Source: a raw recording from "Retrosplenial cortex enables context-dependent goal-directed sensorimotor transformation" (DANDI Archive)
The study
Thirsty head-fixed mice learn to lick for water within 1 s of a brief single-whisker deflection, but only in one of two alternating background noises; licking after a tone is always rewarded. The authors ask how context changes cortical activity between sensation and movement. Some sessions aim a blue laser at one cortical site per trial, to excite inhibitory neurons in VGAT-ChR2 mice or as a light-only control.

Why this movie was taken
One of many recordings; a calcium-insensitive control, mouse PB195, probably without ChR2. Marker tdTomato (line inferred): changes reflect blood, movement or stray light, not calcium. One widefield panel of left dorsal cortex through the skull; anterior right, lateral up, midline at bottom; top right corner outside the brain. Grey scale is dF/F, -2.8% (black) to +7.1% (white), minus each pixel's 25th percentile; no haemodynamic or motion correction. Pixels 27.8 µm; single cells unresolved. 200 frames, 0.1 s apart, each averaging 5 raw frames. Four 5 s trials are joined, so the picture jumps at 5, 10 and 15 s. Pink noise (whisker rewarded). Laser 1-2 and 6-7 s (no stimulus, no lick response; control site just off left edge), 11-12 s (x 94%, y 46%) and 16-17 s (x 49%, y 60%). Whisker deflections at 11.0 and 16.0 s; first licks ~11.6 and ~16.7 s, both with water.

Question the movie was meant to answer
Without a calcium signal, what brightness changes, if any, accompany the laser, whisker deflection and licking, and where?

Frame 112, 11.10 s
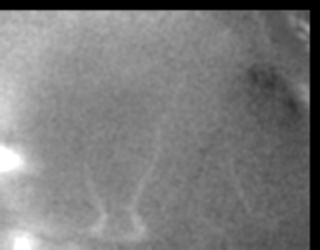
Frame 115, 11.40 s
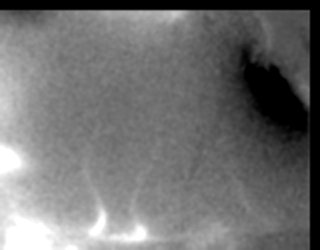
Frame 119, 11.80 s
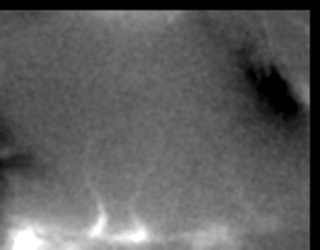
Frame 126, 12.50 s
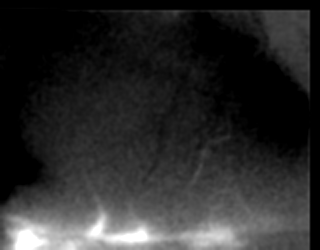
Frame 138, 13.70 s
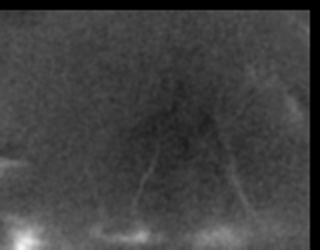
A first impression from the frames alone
The brain margin changes state within about 0.1 s of the deflection and about half a second before the first lick, with nearly the same sequence in both whisker trials. Seen: the strip is bright at 10.8 and 15.9 s and slightly dark at 11.1 and 16.1 s. It is below range by 11.4 and 16.4 s, smaller again just after the first lick (11.8 and 16.8 s), much larger later (12.5-13.0 and 17.6-18.1 s), and gone by 13.7 and 18.5 s. Midline vein endings and the posteromedial patch brighten as the strip darkens. Established: brain motion in awake mice accompanies body movement, and trunk or abdominal bracing can move the brain through venous and spinal pressure. Inference: a whole-body brace or startle moves the brain first, and jaw movement adds a second phase. The margin would then report a preparatory motor state before lick contact. There are only two trials, both with laser light, and a smaller similar shift came at 15.7-15.8 s.

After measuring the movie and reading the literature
Brain-edge darkening accompanies licking, probably from movement
In two mice whose brain glow does not report nerve activity, the front-side edge of the brain image darkened 0.2 to 0.6 seconds before the tongue touched the spout in all nine lick trials examined, most simply because jaw or body movement had already begun, but the same darkening also occurred without a recorded lick.

A thirsty mouse about to lick moves its jaw before its tongue reaches the spout. Does the darkening of the brain margin mark something earlier still, a preparatory brace? That order could not be tested: there is no jaw video, no EMG, and only 0.1 s frames.

The observation itself holds. In 2 of 2 whisker trials the bright margin collapses in the frame starting 0.1 s after the deflection, 0.5-0.6 s before recorded contact, while midline vein endings and the posteromedial patch brighten. The dark area shrinks just after the first lick, grows again and is gone by 13.7 and 18.5 s. The two maps correlate at 0.93-0.97. In the second trial the margin was already falling before the stimulus.

It repeats in a second tdTomato mouse: 7 of 7 lick trials, so 9 of 9 in all, with leads of 0.2-0.6 s. One of these was a lick without a stimulus, the drop starting half a second before it. Laser alone was not enough: 0 of 3 laser trials without stimulus or lick showed it.

Several results narrow this. The no-lick whisker trials of rec_16214286 are poor controls, because three of four sit at the display floor. The fourth darkened (core 4.6%) with vein brightening and no lick response, beginning just before the deflection. Margin drops also occur away from listed lick windows, in 13 of 191 overlapping windows in the same mouse's rec_16214275. The margin therefore reports movement, not licking as such. In stimulated lick trials onset clusters at 0.1 s (7 of 8) although licks range over 0.3-0.8 s. A tight jaw reaction would do this; a startle could too.

The paper puts jaw onset at 103 +/- 12 ms in rewarded-context whisker trials and measures its laser-effect lick latency by spout contact. The margin's onset coincides with the jaw, so the half-second lead needs no earlier motor state. I favour movement starting with the jaw (0.7).

Processing matters. Averaging five raw frames blurs onset by up to 0.1 s; percentile subtraction sets which state looks bright; clipping hides depth. None would create a step at the same phase of separate trials, seen in unclipped pixels, with opposite sign at margin and midline.

The mechanism is inference: shifting or pressing of tissue at a bright edge, perhaps with fluorescent jaw muscle, since these are PV-Cre x tdTomato mice. The nearest paper opened, PMC12119086, already names licking and chewing as strong drivers of brain movement. What is left is a well-timed example in two mice, useful as a warning for frontal-lateral pixels beyond about 100 ms.

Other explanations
1. Whole-body brace or startle ahead of the jaw: about 0.2, not excluded. For: onset clustered at 0.1 s after stimulus; drops without recorded licks. Against: onset coincides with published jaw onset; the no-stimulus false alarm has nothing to startle at; one testable no-lick whisker trial (rec_16214275, 2.9 s, 0.15 s frames) showed no sudden drop. Only two no-lick whisker trials have the display range to test this, and they disagree.
2. Fluorescent jaw muscle as a contributor: about 0.2, overlapping the main explanation, untested. The red controls are PV-Cre x LSL-tdTomato, and parvalbumin is a fast-twitch muscle protein (abstract only). It cannot alone explain the midline veins.
3. Laser light: under 0.03. 0 of 3 laser-only trials with range dropped; two different sites gave maps with r 0.93-0.97; darkness outlasts the laser by about 1.3-1.6 s.
4. Blood flow response: under 0.1 for the first step (too fast, inference); plausible for the later central dimming.
5. Display or processing: cannot make a step timed to the lick trial, but does limit depth and hides darkening in rec_16214286.

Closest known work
Nearest: PMC12119086 (passages opened). GFP controls in mouse cortex; its Discussion says, from experience, that locomotion onset, chewing and licking are the strongest drivers of brain movement relative to the skull. Same: lick-linked motion, calcium-insensitive marker. Differs: two-photon window, and no lick-aligned margin trace in the passages read. What remains as new is only the description: a widefield margin drop 0.2-0.6 s before spout contact in 9 of 9 lick trials of two mice.
PMC8285666 (passages opened): similar preparation with tdTomato controls; no clear whisker response, some positive midline and frontal signals; no margin lead in the passages read.
PMC7318612 (passages opened): licking as one cause of brain movement; two-photon z-motion correction.
PMC13313688 (source, passages opened): jaw onset, not compared with the margin.
PMC3441610 (search abstract only): parvalbumin in fast-twitch muscle.
Searches for the abdominal-pressure brain-motion work found no matching paper.

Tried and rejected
My first count of 0 of 7 no-lick trials was withdrawn: in rec_16214286 three trials have only 0.8-1.2% margin headroom above the display floor, and the fourth has 2.4% and drops by 1.1% (core 4.6%). My claim that no-lick deflections argue strongly against startle was withdrawn for the same reason. 
Laser as cause: rejected. Lick specificity: rejected (spontaneous drops). Pure sideways vessel shift: disfavoured, not excluded. Raw-image registration: impossible from clipped dF/F. PB197 core traces start at the display ceiling, so unclipped margin pixels were used for onset.

